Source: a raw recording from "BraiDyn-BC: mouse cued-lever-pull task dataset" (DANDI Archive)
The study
Mice expressing GCaMP6s in excitatory neurons were imaged across the dorsal cortex over 15 training sessions, while water-restricted, head-fixed animals learned to pull a lever with the right forelimb within 1 s of a tone and hold it for water. The collection was made to relate cortex-wide activity to movement and learning.

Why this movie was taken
It samples training day 7 in an awake male (VG1-GC#63, VGluT1-Cre::Ai162, 184 days old). Imaging is through intact skull; olfactory bulbs at top, visual cortex at bottom, left hemisphere on the left. Left panel: blue-excited fluorescence, fixed contrast. Right panel: blue minus violet dF/F against each pixel's 25th percentile in this clip, -4.6% (black) to +38.1% (white); some blood-flow signal may remain on vessels. Signals are population activity, not single cells. The 199 frames cover 0 to 59.4 s, about 0.3 s apart, each averaging 9 raw frames. Tones (0.2 s): 3.9 s (missed), 8.3 s (pull too short), 16.5 s (successful; water at 16.9 s). Other lever pulls, about every 2 to 4 s from 21.6 s, followed no tone. Highest load-sensor movement: 16-20 and 46-48 s. No scale.

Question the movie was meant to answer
How does activity across the dorsal cortex vary over time and place, and does it relate to tones, pulls, licking, water or body movement?

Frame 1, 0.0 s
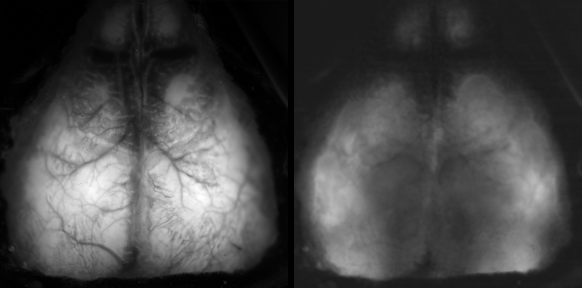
The dorsal cortex here is a sheet of linked areas in both hemispheres: frontal motor cortex behind the olfactory bulbs, somatosensory cortex more laterally, retrosplenial cortex along the midline and visual cortex at the back. Its VGluT1 excitatory neurons carry GCaMP6s, which brightens as spiking lets calcium in and fades over roughly a second or more, so each spot reports summed activity of many cells and their processes, smoothed in time. Callosal axons and shared thalamic and neuromodulatory input normally keep the hemispheres closely matched. The task asks how a tone becomes a right-forelimb pull, which should engage left motor and forelimb areas, and how licking, reward and body movement add wider activity.

Before the first tone, the cortex is already active. Lateral cortex on both sides, probably including whisker and face somatosensory areas and perhaps neighbouring auditory cortex, stands highest above its clip baseline; frontal and posterolateral cortex are moderately raised, while medial parietal and retrosplenial regions stay near baseline. This near mirror symmetry suggests spontaneous or movement-related activity, perhaps whisking or facial movement, rather than a one-limb command, though a single frame cannot show its cause. In raw fluorescence, the bright posterior cortex partly reflects expression and optics, and vessels appear dark because blood absorbs light.

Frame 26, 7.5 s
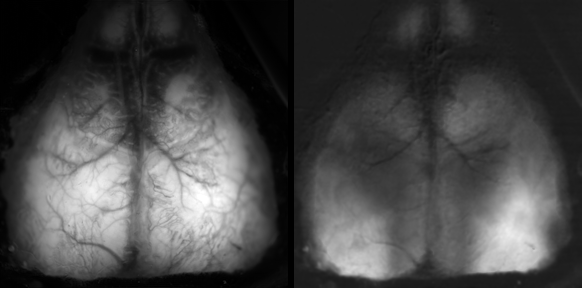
The posterior cortex is now in a strong bilateral surge that began by 7.2 s, before the second tone. Posterolateral areas, mostly visual cortex, jump from near baseline to about 26-35% within 0.3 s, somewhat more on the right, while limb somatosensory and medial parietal cortex stay much lower. Raw fluorescence rises equally. No pull accompanies it and body movement is low; a single lick contact at 7.1 s is the only recorded act. Spontaneous network activity, a change in arousal or visual input could each drive it.

The surge follows a series of changing patterns: lateral activity faded slightly, posterior cortex rose to 20-25% near 2.1-2.4 s while frontal cortex changed little, and a frontolateral band remained by 3.6 s. The missed tone at 3.9 s is followed by no clear change for about 1 s. At 5.1-5.7 s limb and trunk somatosensory cortex becomes the strongest area, near 20%, around a lick contact at 5.4 s and raised body movement, so it more likely reflects movement than the tone. By 6.3 s most cortex had dropped near baseline while the olfactory bulbs peaked, so the bulbs vary partly independently, perhaps with sniffing.

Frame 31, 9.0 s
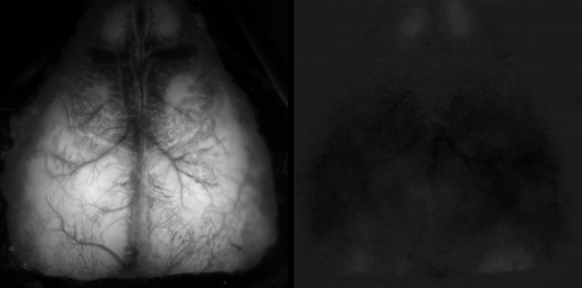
The posterior surge has collapsed, and most of the cortex has fallen into a bilateral low-activity state. Visual cortex lost roughly half its rise within 0.3 s and was nearly at baseline by 8.1 s, before the second tone at 8.3 s, so the tone did not end the surge. The raw fluorescence over posterior cortex also dims by as much. Excitatory cells there probably stopped firing together and calcium was cleared. This fall is faster than the second or more I gave earlier for the sensor's fade.

After the tone, somatosensory cortex on both sides dips slightly below its clip baseline, and only faint frontolateral and medial parietal signals appear near 8.7 s. The tone alone therefore evokes no clear dorsal response for 0.7 s, and no left-sided forelimb signal shows because the lever has not yet moved. By 9.0 s the olfactory bulbs stay modestly raised, and a faint signal returns at the back of visual cortex, more on the right.

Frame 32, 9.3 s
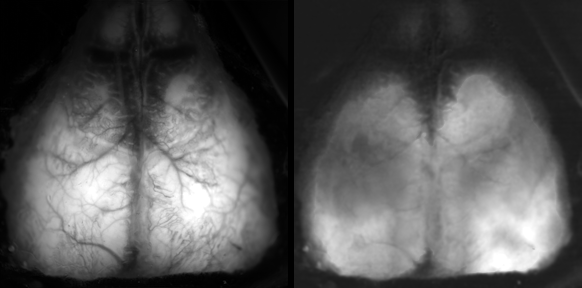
Much of the dorsal cortex swings from quiet to strongly active in about 0.3 s, on both sides, as the mouse pulls the lever at 9.3 s. The right posterolateral cortex, mostly visual, rises most, to about 33-36%, where faint activity had already returned at 9.0 s. Frontal motor, retrosplenial and left visual cortex also rise, to about 15-23%, while parts of somatosensory cortex, especially on the left, lag behind. The olfactory bulbs barely change, again varying separately.

The rise coincides with the too-short pull and comes 1 s after the tone, which itself was followed only by quiet, so the action or the drive behind it is the better candidate than the sound. Such breadth goes well beyond a one-limb motor command and suggests shared thalamic or neuromodulatory drive around the movement. Stronger right than left frontal activity does not fit a simple right-forelimb command.

Raw fluorescence brightens as much as the corrected signal, frontally as well as posteriorly, and the tissue hardly shifts, so neither the violet correction nor brain motion explains the jump.

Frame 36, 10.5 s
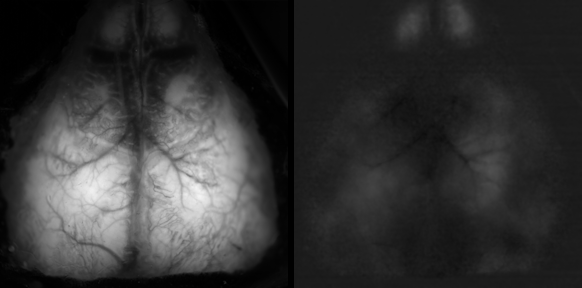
The cortex-wide surge winds down over about 1.2 s, but its areas do not fall together. Posterolateral visual cortex, the strongest at 9.3 s, drops first. Parietal and neighbouring limb or trunk somatosensory cortex, which had lagged, holds its level or rises slightly and becomes the local peak by 9.9 s, more strongly on the right. By 10.2 s most areas have dropped steeply, and by 10.5 s only faint parietal-somatosensory activity remains.

This order fits excitation that starts with the pull and then gives way to sensory input from the body: lick contacts come at 9.6-9.8 s, just as the parietal-limb peak stands out. Travelling spread from posterior cortex remains possible. No tone falls in this interval. Raw fluorescence falls as steeply as the corrected signal, so the drop is a real decline in calcium rather than a correction error.

The olfactory bulbs climb while cortex declines, levelling off by about 9.9 s, roughly 0.6 s after the cortical peak. They therefore seem to follow the surge with a delay; sniffing-related input remains possible.

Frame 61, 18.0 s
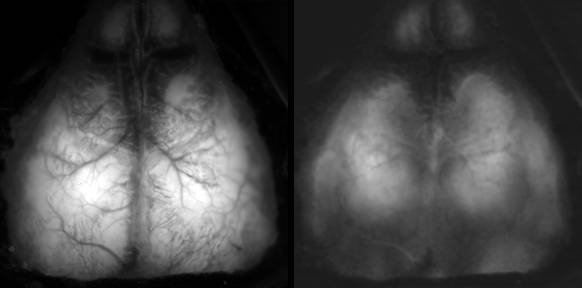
After the rewarded pull, the cortex enters a strong bilateral state centred on frontal motor, limb and trunk somatosensory and neighbouring parietal areas. Raw fluorescence brightens there too, supporting a real calcium rise. Most visual and retrosplenial cortex stays much lower, unlike in the posterior surges. At 18.0 s the mouse is licking, pulling again (17.6-18.3 s) and moving heavily, so licking, posture and sensory feedback probably all contribute. Frontal cortex peaks first, near 17.4 s at about 20%, while limb-trunk cortex is still at its height at 18.0 s. Somatosensory cortex is slightly stronger on the left, as a right-forelimb contribution would predict, but the near symmetry favours whole-body or reward-related drive.

The cortex rose weakly at 15.9 s and was back near baseline in the tone frame at 16.5 s. The sustained rise starts at 16.8 s, with the pull (from 16.6 s) and first licks, just before water. A similar rise at 12.9 s followed no tone but did follow an uncued pull and lick at 12.7 s, so the act, not the tone or water, is the common element. Bright midline vessels in both add a blood-flow or movement signal there.

The olfactory bulbs again climb after the cortex, still rising at 18.0 s.

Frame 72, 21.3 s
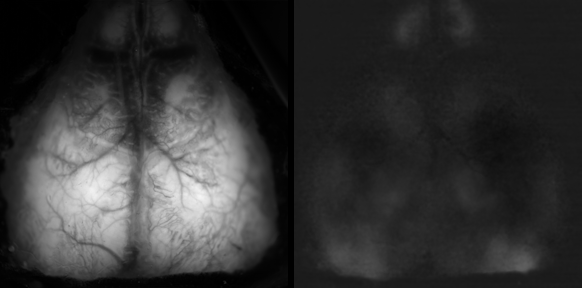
The cortex leaves its movement-and-reward state in stages, ending in quiet soon after the heavy body movement stops near 20 s. Frontal motor cortex fades first, clearly lower by 19.2 s and nearly flat by 20.1 s, while limb-trunk somatosensory and parietal areas stay raised on both sides, still near 20% at 19.2 s. Lick contacts had ended at 18.1 s and the lever was released at 18.3 s, so continuing body movement, rather than licking or pulling, best explains the persistence. Between 20.1 and 20.7 s these areas drop steeply too, and raw fluorescence dims over them, supporting a real fall in calcium. The timing strengthens the link to whole-body movement, though arousal could end together with it.

Posterior visual cortex follows its own course, rising through 19.2 s, especially on the right, and remaining the main cortical activity at 21.3 s. The olfactory bulbs peak later still, near 19.8 s, and then fade. Somatosensory cortex ends near or slightly below baseline, more on the right, as after the second tone; reduced firing or delayed blood-flow signal could explain this.

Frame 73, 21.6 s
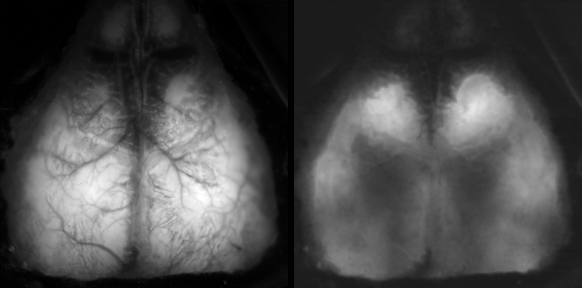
Frontal motor cortex switches on abruptly in both hemispheres, going from near baseline to about 28-29%, the strongest activity in the cortex, within one 0.3 s step. No tone precedes it, but an untriggered lever pull begins at 21.6 s, so it probably reflects a self-initiated action: preparing or making the pull. A single lick contact comes only at 21.8 s and body movement is low. The pull and the rise are too close in time to order.

Lateral cortex, probably whisker and face somatosensory areas, rises moderately, as do visual and retrosplenial cortex. Medial limb-trunk somatosensory and parietal cortex stays low, near 5%, unlike at 18.0 s, so motor drive can occur without the body-feedback pattern seen then. The olfactory bulbs dim slightly. Raw fluorescence of the dim frontal tissue rises by about 30% as well, so the size is not made by the blood-flow correction.

Left and right frontal cortex are almost equally active, so this right-forelimb pull recruits motor cortex in both hemispheres rather than mainly the left.

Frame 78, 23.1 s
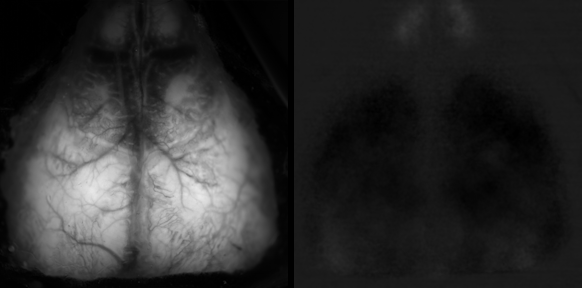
Activity shifts from frontal motor to posterior cortex within 0.3 s, then the whole dorsal cortex falls into quiet. At 21.9 s, during the pull, visual cortex peaks on both sides, with the right posterolateral side strongest, while frontal cortex is already fading. Limb-trunk somatosensory cortex stays comparatively low between them, so a simple wave sweeping straight back is unlikely; long-range frontal-posterior connections, a lateral route or separately timed arousal input could explain the order.

Most areas drop steeply by 22.2 s, and posterolateral cortex fades last. By 23.1 s, frontal and somatosensory cortex lie below their clip baseline, which marks one of their quieter moments; reduced firing or delayed blood-flow signal could contribute. Raw fluorescence falls as far as the corrected signal, supporting a real loss of calcium.

No strong limb-trunk response follows this pull, which came with only one lick contact and little body movement. Moving the lever alone therefore does not produce that state. The olfactory bulbs brighten from 21.9 s, peak near 22.5 s and remain raised as cortex quiets, again following the cortical peak late.

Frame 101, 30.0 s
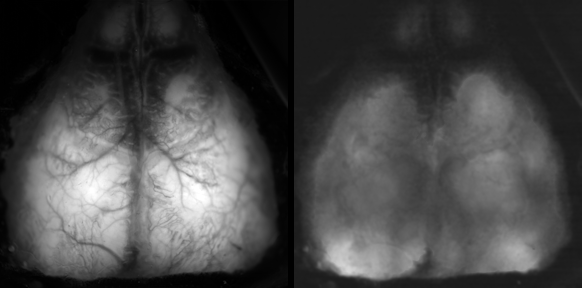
The cortex runs through two active bouts separated by a bilateral quiet state at 27.6 s. The first begins weakly in medial frontal, lateral and posterolateral areas at 24.3 s, then in paired retrosplenial strips by 24.6-25.2 s, just before an untriggered pull at 25.4 s; it broadens with the pull and licking (25.4-25.8 s) and ends strongest in visual cortex at 26.4 s. Large veins shine at 25.5 s and darken by 26.4 s, a blood-flow or movement signal on the vessels, while raw fluorescence rises in the tissue too.

The second bout has two steps. At 28.5-28.8 s motor cortex on both sides and lateral, probably whisker-face, somatosensory cortex rise, more so on the right, 0.7-1.0 s before the recorded pull at 29.5 s; they partly fade by 29.4 s. This may be preparation or an unrecorded movement; in other mice, cortical activity predicts self-initiated pulls seconds ahead (PMC9671502). With the pull and licking, activity broadens again: by 30.0 s visual cortex leads, broadest on the left, and limb-trunk and parietal areas have filled in. Limb-trunk recruitment accompanies the two pulls with sustained licking, which supports the body-feedback idea.

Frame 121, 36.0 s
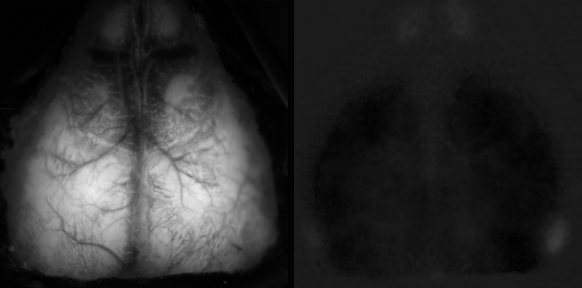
The cortex finishes one active bout, runs two brief pull-linked bouts and then falls quiet. By 30.9 s frontal motor cortex has faded while limb-trunk somatosensory and parietal areas form matched peaks on both sides, outlasting the lever and lick contacts, which ended near 30.3 s. That fits body feedback after motor drive. With the next pull, at 32.2 s, frontal and lateral, probably whisker-face, cortex rises first, to about 25% by 32.4 s; posterolateral cortex peaks at 32.7 s, near 30%, with limb-trunk areas low, and all fade by 33.3 s. Most cortex is below its clip baseline at 33.9 s.

A third bout follows the pull at 34.3 s: frontal, lateral and right posterior cortex reach about 15-23% at 34.2-34.5 s, while limb-trunk cortex and left rear visual cortex stay low, then activity ebbs through 35.1 s to quiet at 36.0 s. Each bout starts with a pull, so self-initiated action, with whatever arousal accompanies it, is a better account than a free-running rhythm. Limb-trunk recruitment is strong only after the pull with prolonged licking.

A small focus persists at the far right posterolateral edge, possibly lateral visual or auditory-temporal cortex; raw fluorescence rises there too, though an edge artefact is possible.

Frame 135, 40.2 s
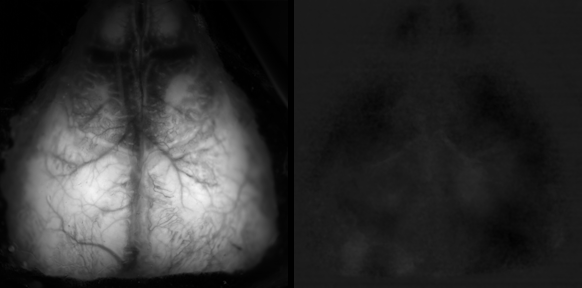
The cortex stays mostly quiet until about 37.5 s, then frontal motor cortex switches on strongly in both hemispheres by 38.1 s, to about 27%. A band of lateral, probably whisker-face, somatosensory cortex joins it, while medial limb-trunk and parietal areas stay comparatively low. An untriggered pull begins at 38.0 s with one lick contact at 38.2 s, so this is probably the motor side of a self-initiated pull, as at 21.6 s. Raw fluorescence rises by the same amount, so the bright vessels do not account for its size.

Posterolateral visual cortex never exceeds about 8% in this bout, and by 38.7 s only weak, broad activity remains. The frontal-to-posterior order I described earlier is therefore not obligatory for a pull. At 39.6 s modest activity instead lies along the midline, in medial frontal and retrosplenial cortex, while lateral cortex is below baseline. Retrosplenial and secondary motor cortex are directly connected in mice (PMC12014379), and the strips spread well beyond the midline vein, which is no brighter than they are, so shared neural activity is likelier than blood flow alone. By 40.2 s quiet returns, with faint parietal and posterior patches.

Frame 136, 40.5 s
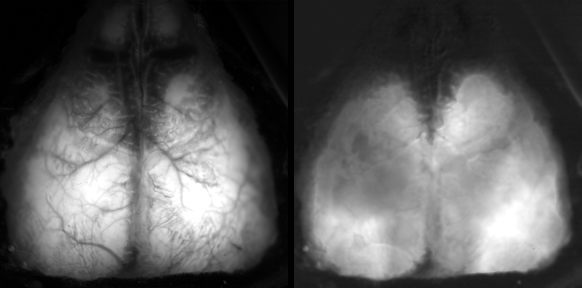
The cortex jumps from bilateral quiet to a broad active state within one 0.3 s step, with frontal motor and posterolateral, mostly visual, cortex rising together. The right posterolateral side is strongest, while left limb-trunk and neighbouring somatosensory cortex lags. No tone precedes this, but the lever is pulled at 40.4 s, just before this frame. The pattern closely repeats 9.3 s, which also coincided with a pull, so the pull rather than the tone is what the two surges share. No lick contact is recorded and body movement is low, so neither licking nor heavy movement is needed. Shared thalamic or neuromodulatory drive around the self-initiated act is a plausible cause. Frontal and posterior areas can appear together as well as in sequence, although a lag shorter than 0.3 s would be missed.

Raw fluorescence brightens in every region, by about 20-26% frontally and 35-40% posterolaterally, supporting a real calcium rise. Faint brightening of structures off the brain matches cortical light scattered onto them. The olfactory bulbs barely take part, which argues against a uniform light change.

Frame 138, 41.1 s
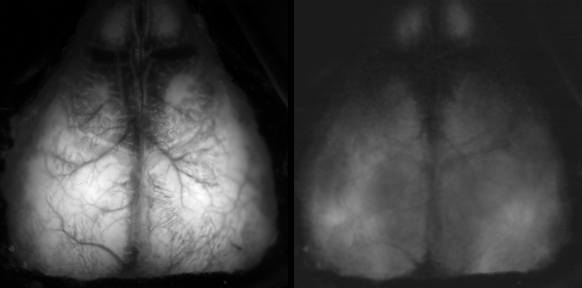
The cortex-wide surge collapses within about 0.6 s, leaving weak activity mainly in posterolateral, mostly visual, cortex on both sides. Frontal motor cortex falls furthest toward baseline by 41.1 s. The right-sided bias also disappears: the left posterolateral focus is now at least as strong as the right, and a faint band extends forward from it into left lateral somatosensory cortex. Excitatory populations in the two hemispheres are therefore probably quieting at different rates after a shared drive ends.

After the similar surge at 9.3 s, parietal and limb-trunk somatosensory cortex became the local peak, but here these areas fade without a clear peak. The earlier pull was followed by lick contacts and more body movement, whereas this one has no licking and little movement. Different body feedback is thus a likely reason why the same starting pattern has different sequels.

Raw fluorescence falls with the corrected signal in all these areas, supporting a real loss of calcium. The olfactory bulbs brighten as cortex quiets, repeating their delayed rise after cortical peaks.

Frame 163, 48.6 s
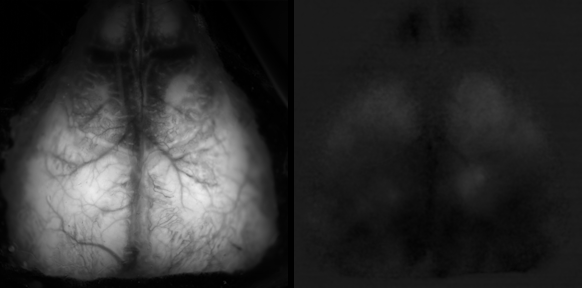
The cortex passes through two strong pull-linked bouts, and the contrast between them ties limb-trunk somatosensory activity more firmly to licking and body movement. After deep bilateral quiet at 42.3 s, frontal motor cortex leaps to about 30% at 42.9 s, with an untriggered pull, and at 43.2 s right posterolateral and lateral cortex peak near 30-34%. Limb-trunk and neighbouring parietal patches stay dark inside this active surround; no licking is recorded and body movement is low. By 43.5 s the bout is fading.

After another quiet state at 45.0 s, paired retrosplenial and posterior activity appears by 45.6 s. Nearly all dorsal cortex surges at 45.9 s, with a pull and licking from 45.8 s, posterior cortex reaching about 28-35%. Heavy movement follows. Frontal and posterior areas decline while limb-trunk and parietal patches hold near 20% to 47.1 s and dominate both hemispheres at 47.4 s. Raw fluorescence rises over them too. Sensory feedback from the moving body probably sustains this, as around 18-20 s, though arousal or motor-related input could contribute.

By 48.6 s only a weak right parietal-limb focus and faint frontal activity remain. The olfactory bulbs peak at 47.1 s, after the cortex, and have faded.

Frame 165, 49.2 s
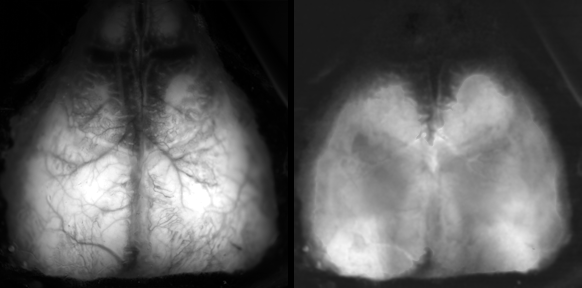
The cortex builds from quiet into a broad bilateral surge over about 0.6 s, with frontal motor cortex leading. Weak frontal activity, already present at 48.6 s, strengthens by 48.9 s, when two matched retrosplenial strips also stand out beside the midline and visual cortex rises modestly. By 49.2 s posterolateral, mostly visual, cortex on both sides has overtaken frontal cortex, while limb-trunk somatosensory cortex lags and its right parietal-limb focus no longer stands out.

The final pattern resembles 9.3 and 40.5 s, and its slower build suggests that frontal cortex may lead such surges, with retrosplenial cortex perhaps helping link it to visual areas. No tone precedes it and heavy movement is over, but an untriggered pull begins at 49.0 s, with a single lick contact at 49.3 s, so a self-initiated act is again the likely trigger. Because the first clear step straddles the pull onset, the slower build may partly reflect when the frames fall.

Raw fluorescence brightens by the same amount in frontal, parietal and posterior cortex, supporting a real calcium rise; the midline vein also shines, a separate vessel signal. The olfactory bulbs barely participate.

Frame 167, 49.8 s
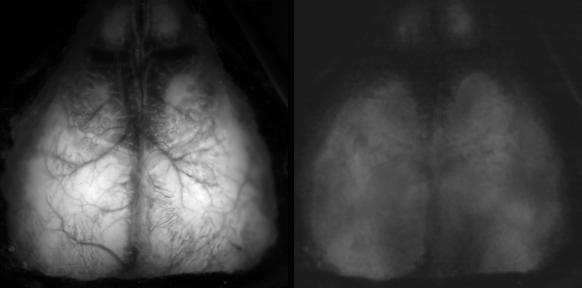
The cortex-wide surge collapses on both sides in about 0.6 s, most steeply where it was strongest. Posterolateral, mostly visual, and frontal motor cortex lose much of their rise by 49.5 s, while limb-trunk somatosensory cortex, which had lagged, falls less, so the areas briefly even out. The matched retrosplenial strips fade too. By 49.8 s only weak activity remains, in posterolateral cortex, left lateral somatosensory cortex and a right lateral parietal patch, with right medial posterior cortex lowest.

A brief shared drive tied to the pull, which ended at 49.4 s, has probably stopped, leaving local circuits to quiet at different rates. As at 41.1 s, no limb-trunk or parietal peak follows, and again there is little licking or body movement, so the parietal sequel after 9.3 s is not the rule for a pull.

Raw fluorescence falls with the corrected signal throughout, supporting a real calcium fall, although the midline vein stays bright at 49.5 s and should not be read as tissue activity. The olfactory bulbs brighten as cortex quiets, as they did at 41.1 s, perhaps with sniffing.

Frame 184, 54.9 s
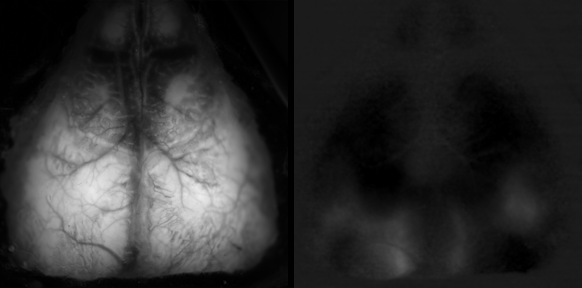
The cortex falls into deep bilateral quiet by 50.7 s, then runs two pull-linked bouts without licking. Retrosplenial strips rise first, at 51.0-51.3 s, before an untriggered pull at 51.6 s. With the pull, frontal motor and lateral, probably whisker-face, cortex are high while visual cortex is low; at 51.9 s posterolateral visual cortex peaks, mainly on the right at about 33%, and by 52.2 s it remains the main activity. Limb-trunk patches stay low, and lateral activity already reaches toward posterior cortex, which favours a lateral route, although separately timed inputs remain possible.

At 53.1 s retrosplenial and medial frontal strips again stand alone, before the next pull at 53.5 s. The vein between them is darker, so this medial activity is probably neural and might belong to preparing the act. Frontal, lateral and retrosplenial cortex then surge at 53.7 s, frontal to about 20%, while rear visual cortex stays at baseline: this pull does not recruit it. All decline through 54.0 s to below baseline frontally by 54.9 s. Faint, unmatched foci remain, in left medial visual cortex and right lateral posterior cortex, so the hemispheres can diverge when shared drive is weak.

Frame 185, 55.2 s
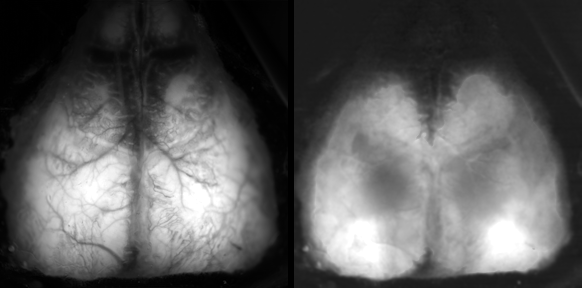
The cortex jumps from deep bilateral quiet into one of its strongest, broadest surges within one 0.3 s step. Posterolateral, mostly visual, cortex reaches the top of the display range in two nearly matched peaks, while frontal motor, lateral and retrosplenial areas rise together; lateral cortex is stronger on the left. Limb-trunk somatosensory and neighbouring parietal cortex again lags, especially on the left. The peaks do not coincide with the faint foci at 54.9 s, so shared thalamic or neuromodulatory input is a better guess than simple growth of those foci.

No tone precedes the surge, but the lever is pulled from 55.1 s, just before this frame. No lick contact is recorded and body movement is low, so the drive belongs to the pull itself or to the arousal around it. Frontal cortex was below baseline just before, so the frontal lead I suggested at 49.2 s is not required, although one shorter than 0.3 s would be missed.

Raw fluorescence brightens equally, by about 20-25% frontally and 36-42% posteriorly, supporting a real calcium rise across the breadth of the surge. The olfactory bulbs barely participate, as in the earlier surges.

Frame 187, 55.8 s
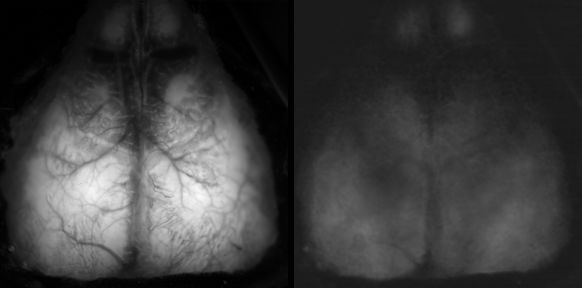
The cortex-wide surge collapses on both sides within about 0.6 s, like those at 40.5 and 49.2 s, without lasting activity. Posterolateral, mostly visual, cortex falls steeply, from about 38% to 23% and then 11%, but is still the local peak at 55.5 s, with the two sides staying nearly matched. Frontal motor, lateral and retrosplenial areas drop alongside it; lateral cortex stays stronger on the left. Left limb-trunk somatosensory cortex stays lowest of the main areas at 55.2-55.5 s and no parietal peak follows, again unlike the sequel to 9.3 s. With no licking and little body movement recorded, body feedback is probably weak here.

By 55.8 s weak activity remains in posterolateral and lateral cortex, with a faint left medial frontal patch. A brief shared drive around the pull, which ended at 55.3 s, has probably stopped. Raw fluorescence falls just as fast, so the collapse is not made by the correction; so quick a drop leaves little room for continued firing. The olfactory bulbs brighten, more on the right, as after the surges at 40.5 and 49.2 s, perhaps with sniffing.

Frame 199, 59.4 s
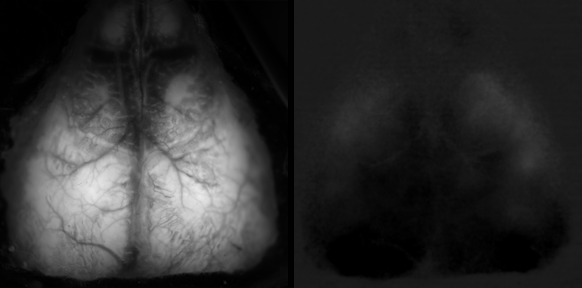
The cortex sinks into quiet, fires one more bilateral surge, then returns mostly to quiet. Frontal and lateral somatosensory cortex fall below baseline first, by 56.4 s; posterior visual cortex follows, and by 57.6 s its rear part is deeply low on both sides. An untriggered pull at 57.9 s, without licking, brings frontal motor and lateral cortex to about 12-15% at once, and at 58.2 s these and posterolateral areas are high together, with the strongest peak on the right, while rear visual cortex stays near baseline. The peak lies in front of that region, perhaps in higher visual or parietal-temporal areas, so "mostly visual" may be too broad a label for such surges.

Rear visual cortex was also left out of the surge at 53.7 s, so its neurons can repeatedly be less excitable or miss the shared drive, although delayed blood-flow signal could deepen the dip. Raw fluorescence shows the same pattern, rising in the active areas and hardly at the rear.

By 58.8 s mainly a right posterolateral focus persists. At 59.4 s weak frontolateral activity, probably including whisker-face areas, appears on both sides, stronger on the right, while visual cortex is again deeply low.

